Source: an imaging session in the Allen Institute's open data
# Two motor cortex neurons that peak at different moments, and how one reward sets up the next

Two neurons in a mouse's motor cortex were given joint control of a water spout. Either could bring it slowly towards the mouth, and together they moved it five times faster. In 24 minutes they never became more synchronous. One peaked just after the spout arrived. The other burst when the spout was pulled away, and did so strongly only if the mouse had just been drinking.

Pulling the spout away was also how each trial began. The neural aftermath of one reward therefore became part of the command for the next. A trial succeeded 80% of the time after a success and 21% of the time after a failure. The mouse twice won twenty trials in a row, yet ended the session doing worse than in its first minutes. Some of what looked like skill appears to have come from this carry-over, including a burst that was there from the first reward.

## The circuit and the experiment

Layer 2/3 of motor cortex combines sensory input with signals about ongoing and planned movement. A brain-computer interface tests how freely its neurons can be reassigned, because the experimenter decides which cells matter. In the single-neuron version of this task, mice typically raise the chosen cell's activity within tens of trials while most neighbours change little (Daie and colleagues, 2026, preprint). That study deliberately chose cells with weak responses at the start of a trial, since such responses can earn rewards without any learning.

Here a head-fixed, nine-month-old female mouse was imaged 125 micrometres deep in primary motor cortex, near the top of layer 2/3. Twelve hand-picked cells in a field about 0.8 mm across were followed at 30 frames per second through four minutes of rest and then 138 trials. Their cell types and the mouse's training history are not recorded. Activity is given as calcium fluorescence, in percent of each cell's resting brightness, and is an indirect measure of firing.

Each trial began with the spout withdrawing to 6 mm from its reward position, followed 0.18 seconds later by a tone. The spout then had ten seconds to return in eleven or twelve steps of about half a millimetre. Its pace depended on how far the two controlling cells exceeded their brightness thresholds. On arrival, a lick released water. This happened on 71 trials. The next trial began about four seconds after the reward, once the controlling cells had briefly quietened.

All measurements below come from this one session. I call the two controlling cells the arrival neuron and the withdrawal neuron.

## Coincidence paid, but the two cells stayed apart

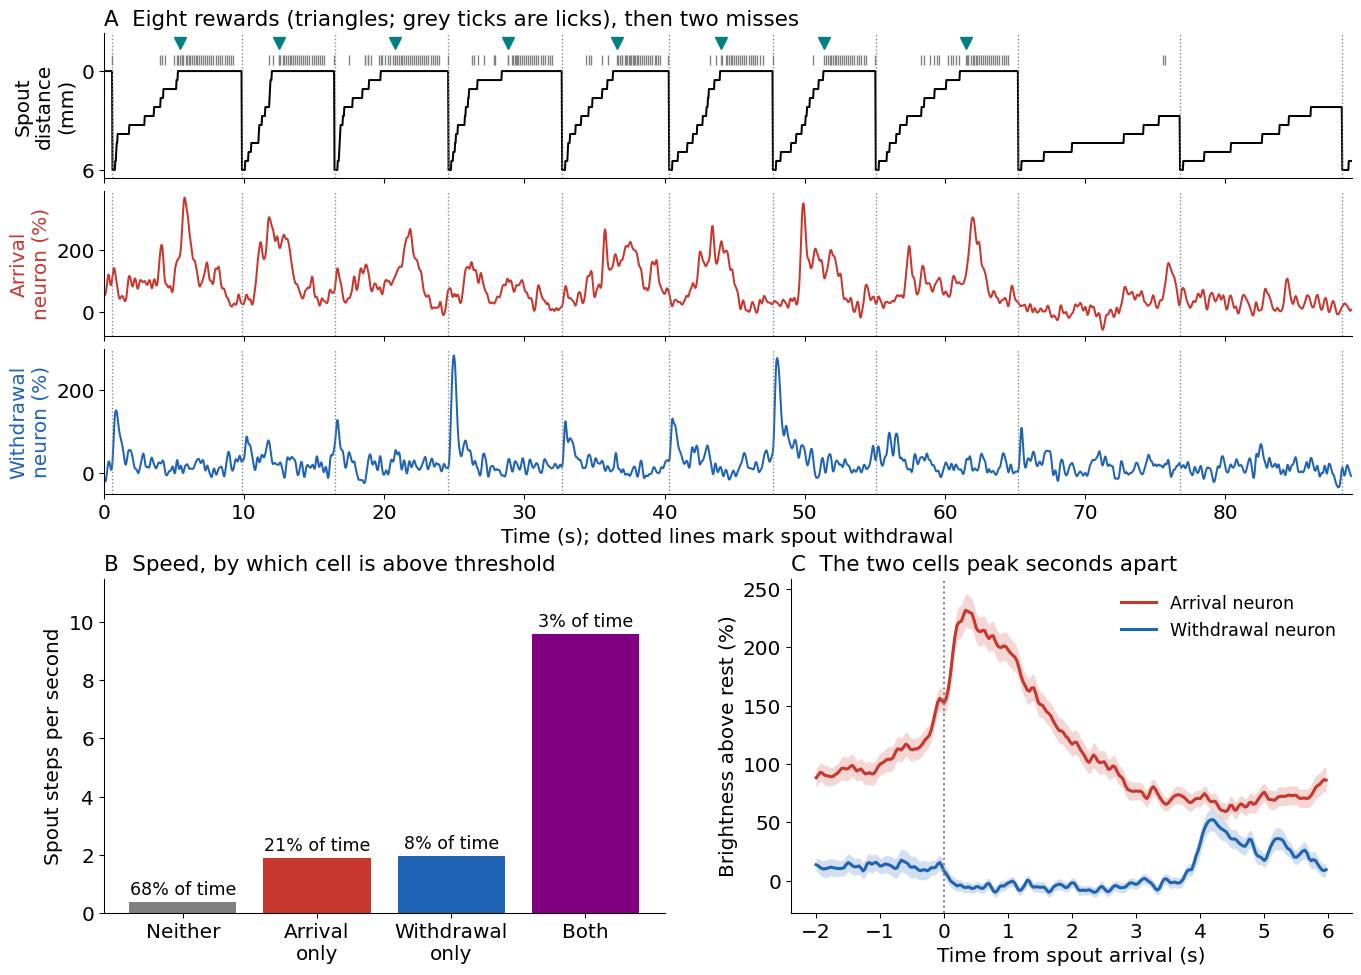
The spout advanced at 1.9 steps per second when either cell alone was above threshold, and at 9.6 when both were. Even at equal combined brightness, the pair moved it about three times faster than one cell. Joint activity filled only 3% of the time in which the spout could move, but produced 28% of its steps. The spout also crept forward when both cells were quiet, probably because measurement noise crossed the thresholds. A typical failed trial still collected six steps.

The cells did not exploit this advantage. They were above threshold together in 3.2% of frames, against 3.4% expected if they were independent within each trial. Apart from slow drift, their activity over the whole task was slightly opposed, with a correlation of −0.12 where chance lay within ±0.05. The values for the three thirds of the session were −0.11, −0.10 and −0.16. Successes in those thirds numbered 24, 31 and 16 out of 46.

The likely reason is that the two cells are driven by different events, about four seconds apart. A general rise in effort would not bring their peaks together. That would take a change in the inputs to one of them, or a new movement that recruits both. Neither showed itself in 24 minutes, which does not mean that longer training would fail.

## One neuron bursts at the removal of a spout that has just given water

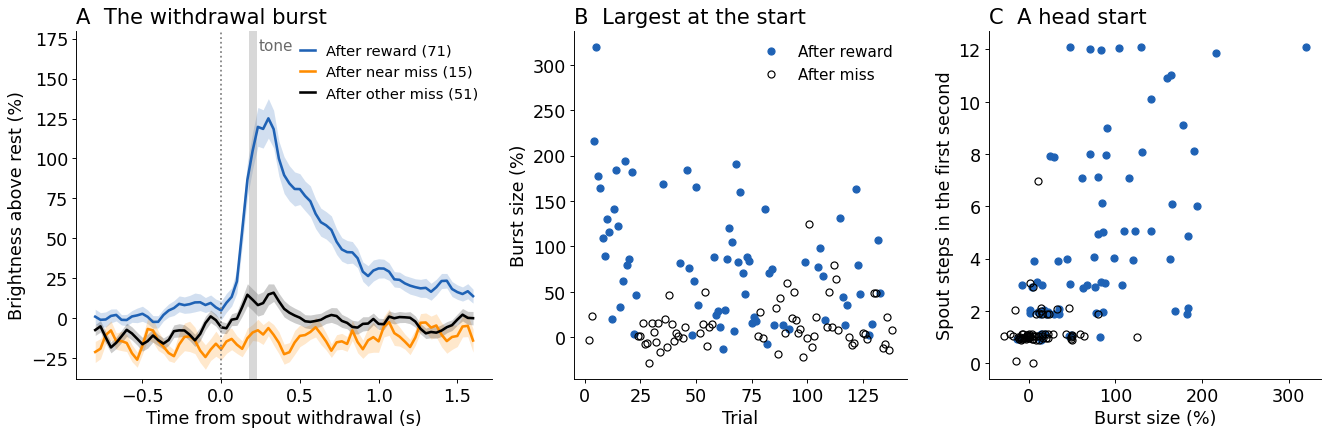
The withdrawal neuron was mostly quiet during the approach and during drinking. When the spout was pulled back after a reward, it brightened by 81% on average over the following half second or so. After a failed trial, the same tone and a withdrawal produced only 13%. The burst began about 0.15 seconds after the spout started to move, just before the tone, and had mostly faded within a second. The tone is therefore an unlikely trigger.

The burst did not simply grow with the distance the spout travelled. In 15 near misses the spout came within about a millimetre of its goal, and in 14 of them the tongue touched it shortly before it left, though mostly in scattered licks. Withdrawal then evoked just 5%. Nor did the burst follow a slow change in alertness, because it switched within one trial. It averaged 102% after the first reward that ended a run of failures, and 10% after the first failure that ended a run of rewards. Accounting for brain movement and for the glow shared with quiet cells left it intact.

This response was not acquired during the session. The very first withdrawal after a reward evoked over 200%. The burst then shrank, from 124% over the first twenty opportunities to 59% over the last twenty, even though it helped to earn water. An early shift in focus that dimmed the cell accounts for part of this. Relative to the cell's baseline at the time, the fall was from 102% to 65%, which could reflect habituation.

The mouse was still licking in the last second before all 71 withdrawals that followed a reward. My guess is that the cell responds to the interruption of rhythmic drinking, either as a tongue that suddenly meets nothing or as the movement that follows. It could instead be a touch response that recent reward enables, or one that needs the spout fully at the mouth. Withdrawing the spout at unpredictable moments, with and without water, would separate these possibilities.

## The other neuron does most of its work too late

The arrival neuron mattered for success. While the spout could move, it averaged 81% above rest on rewarded trials and 17% on failed ones, as expected for a cell that drives the spout. Its largest response, however, came when the job was done. It peaked at 230% above rest, 0.4 seconds after arrival, and its brightest moment followed arrival on 59 of the 71 rewarded trials. On those 71 trials, 64% of its signal above threshold came after the spout had arrived, a period that made up 46% of the time.

The lag of the calcium signal accounts for some of this, but the cell stayed near its peak for about a second. It also followed the spout on the thirteen fastest trials, which were over in under two seconds. There it rose from 118% just before arrival to 181% afterwards. It then subsided as the lick bout went on, to about 100% two to three seconds after arrival.

Unlike the withdrawal burst, this response grew. In the second after arrival it averaged 163% over the first twenty rewards and 263% over the last twenty. That is partly because late rewards more often followed a failure, when the response was larger (298%, against 187% after a success).

The simplest reading is that this neuron takes part in reaching for the spout and starting to drink. Motor cortex neurons are known to encode features of licking, such as its direction (Mayrhofer and colleagues, 2019). The mouse could then move the spout by attempting or preparing that act early. This remains a guess, because water typically came within a tenth of a second of arrival, licks were detected only on contact, and movements of the jaw, whiskers and limbs were not measured.

## Three other cells detect the last half millimetre

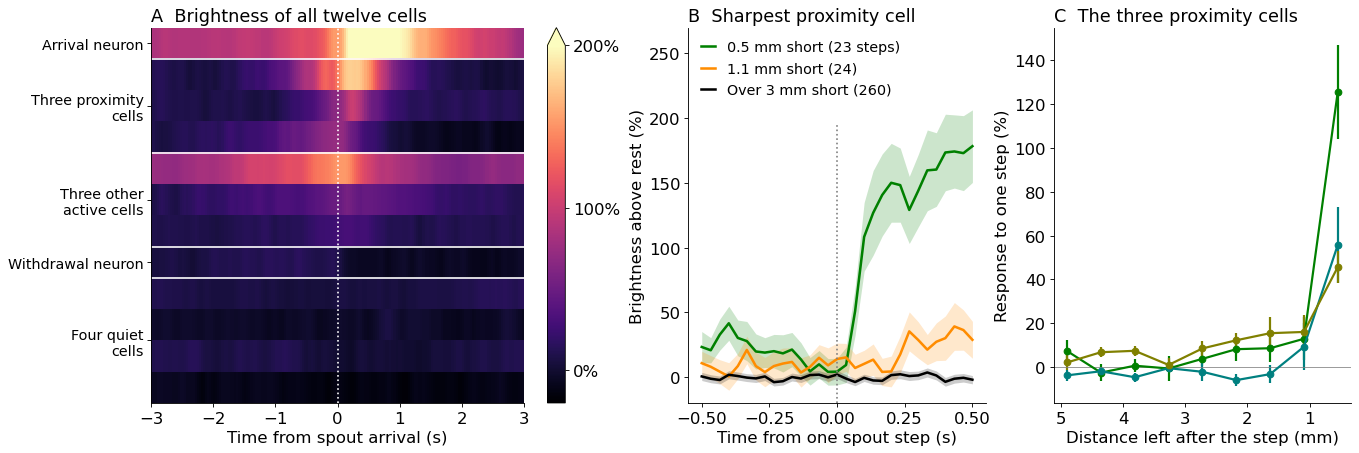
The arrival neuron had company. Six of the ten cells with no control over the spout also brightened around arrival, by 17% to 146% relative to a few seconds earlier. Each rise exceeded what randomly shifted event times produced. All seven cells peaked between about the moment of arrival and 0.4 seconds later. The largest responses shrank but survived when brain movement and shared background were taken into account, while the weaker ones were less secure.

Because the spout moved in discrete steps, it also probed these cells at known distances. Three of them, the proximity cells, strongly preferred the end of the approach. Isolated steps that left the spout more than 3 mm from its goal changed their brightness by 5% or less. The step to 1.1 mm raised it by 9% to 16%. The next step, identical in size but ending 0.5 mm short, raised it by 126%, 56% and 46%. The weakest of the three had begun to respond from about 2 mm. The sharpest responded within about a tenth of a second, and did so on 19 of 23 such steps.

Water was not required. Eight failed trials ended with the spout 0.5 mm short, and the step that brought it there raised the three cells by 214%, 70% and 58%. They also responded to four such steps with no tongue contact, though that is a small sample. Licking as such did not sustain them. Two to three seconds after arrival they were back within 13% of rest, while the mouse was still licking 6.5 times per second.

The short delay and the abrupt boundary suggest touch. In the published version of this task, a pole attached to the spout signals its approach through the whiskers (Daie and colleagues, 2026). Such a pole, or the spout itself, may meet the whiskers or lip at that position, with the signal relayed from somatosensory cortex. A rapidly triggered mouth movement would look much the same. In another interface task, neurons in mouse higher visual cortex responded more to a cursor that the mouse controlled, especially near its target (Clancy and Mrsic-Flogel, 2021). Here a signal of being almost there appears in the same field of view as the neurons issuing the command, but it need not imply any knowledge of the goal.

The arrival neuron showed no clear fast response to these steps. That comparison is biased, however, since a strong response would itself have triggered another step and the first would no longer have been isolated.

## A reward gives the next trial a head start

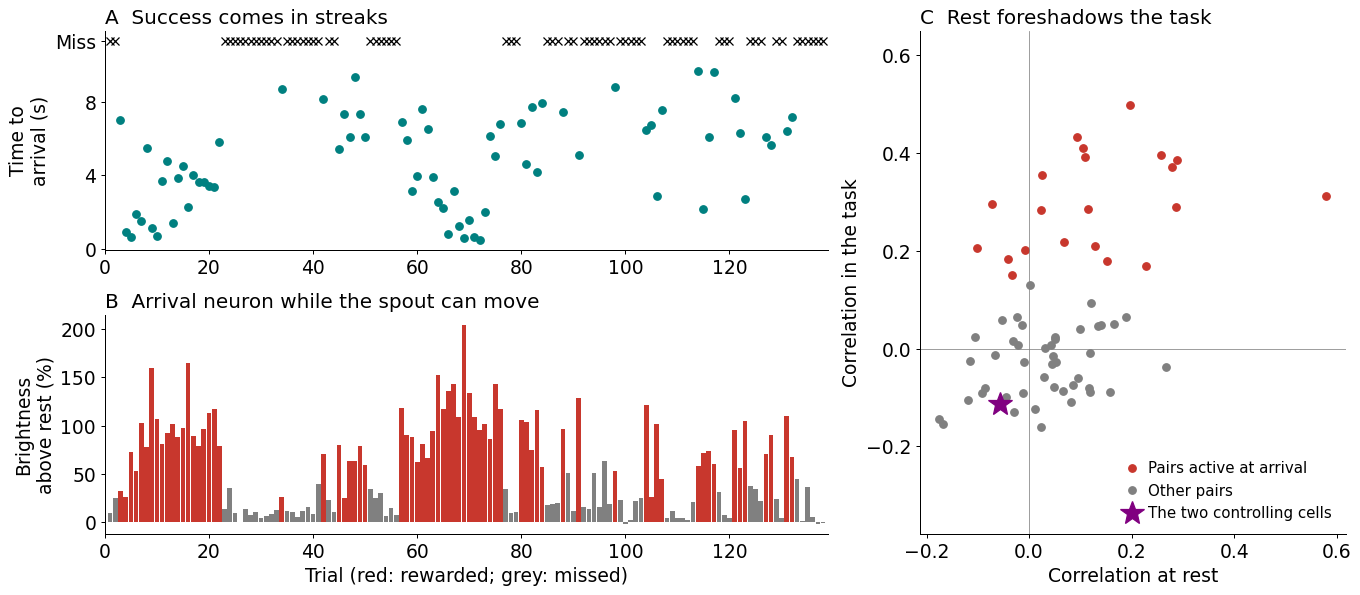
Success followed success on 57 of 71 occasions, and followed failure on 14 of 66. That gap of 59 percentage points is too large to reflect only good and bad stretches of the session. Reordering outcomes within blocks of ten trials left a gap of about 22 points. The experimenter adjusted the thresholds four times in the first 53 trials, but after the last adjustment the success rates were still 77% and 24%.

The two neurons supply one direct mechanism. In the first second of a trial that followed a reward, the arrival neuron stood 63% above rest, compared with 27% after a failure. The withdrawal neuron's burst landed on top of this activity. The spout took 4.9 steps in that second after a reward, against 1.3 after a failure. Successful trials took a median of 3.9 seconds in the first case and 7.0 in the second.

The arrival neuron's contribution was more than a fading tail. Just before withdrawal it was actually brighter after a near miss (101%) than after a reward (60%). After a reward it roughly held its level. After a near miss it fell to 24% in little over a second, no burst joined it, and the spout took only 1.4 steps.

Both cells contributed, as their control of the spout implies. Among trials following a reward, the head start grew with the size of the burst (rank correlation 0.51) and with the arrival neuron's level in that same second (0.70). Each relation held when the other cell was accounted for. On the 14 trials where a streak broke, the burst had been about half its usual size, 46% against 90%, though without the first long streak that difference was within chance. The burst was about the same size in the second long streak as in the poor stretch that followed, roughly 60%, yet the head start fell from 6.5 steps to 3.3. What differed was the arrival neuron, whose starting level halved.

The head start is only part of the explanation. After a reward, all 37 trials that gained four or more steps in the first second succeeded. But so did 59% of the 34 that gained three or fewer, against 20% of such trials after a failure. More than two seconds into a trial, with the spout still distant, the arrival neuron stood at 41% after a reward and 17% after a failure. Reward may leave the mouse, and this group of cells, in a more engaged state for several seconds, or a spell of engagement may produce both successes. Daie and colleagues likewise found that population activity stayed elevated from one reward until the next trial began.

The loop may thus have two self-sustaining conditions. Drinking primes both neurons, and they fetch the spout for more drinking. After a failure both are soon quiet, so the spout usually stays far away and the events that would excite them rarely occur.

The apparatus does not explain the first slump. Around the fifth consecutive failure, a small shift in focus dimmed the withdrawal neuron by about 18%. But the arrival neuron had already gone quiet at the first failure, and failed trials collected about six steps both before and after the shift. The mouse licked about 15 times in the two seconds after water both early and late in the session. That argues against outright satiety as the cause of the late decline, though not against waning effort.

## The resting circuit already contains the grouping

At rest the arrival neuron exceeded twice its usual brightness for only 1.5% of the time. On rewarded trials it did so for 42%. Across the 52 failures that followed another failure the figure was 4%, and in the 41 quietest, in which the spout stayed more than 2 mm away, it was 1.6%. In a slump this cell came close to its resting state, despite a tone every eleven or twelve seconds.

The cells' partnerships were visible before the first trial. The seven that later brightened at arrival had a mean pairwise correlation of 0.13 at rest, against 0.03 for the other pairs, and this rose to 0.30 in the task. Across all 66 pairs, resting correlation predicted task correlation with a coefficient of 0.47, which relabelling the cells almost never matched. Leaving out the one large spontaneous burst barely changed the result. The two controlling cells were already unrelated at rest, with a correlation of −0.06.

The task seems to have recruited an existing group, to which only one of the two controlling cells belonged. Local connections could hold that group together. So could a common input that accompanies spontaneous mouth movements, which were not monitored during rest.

## Four cells stay out, and suppression is doubtful

The remaining four cells had no substantial response to arrival, withdrawal or the tone. At least one was clearly capable of firing. It produced large transients for 2% of the rest period, as much as any other cell, yet its brightness did not change on average at reward. The excitation at arrival therefore picks out particular neurons and is not a glow across the whole field.

The other three dimmed by 3% to 9% around arrival, and one of them recovered to slightly above rest late in the drinking bout. Local inhibition recruited by the active group could cause such dips. However, the brain also shifted in depth by an estimated two micrometres at that moment, and the smaller lasting shift earlier in the session dimmed these same cells by 11% to 17%. The dips cannot be counted as inhibition. The same comparison shows that movement is far too weak to explain responses of 100% or 200%.

## What this session adds

These twelve selected cells cannot give proportions for motor cortex as a whole, and no pathway was tested directly. They do show that superficial neurons within one small field can divide a simple act finely, marking the spout's last half millimetre, its arrival and its removal after drinking. Once two such neurons control the spout, their responses to its movements feed back on those movements. Here that feedback, together with a longer-lasting rise in the arrival neuron's activity, offers an explanation for streaks of perfect performance with no gain in coordination between the cells. It also makes a testable prediction: a pause of several seconds between withdrawing the spout and handing control back to the neurons should remove most of the head start, and shorten the streaks without abolishing them.

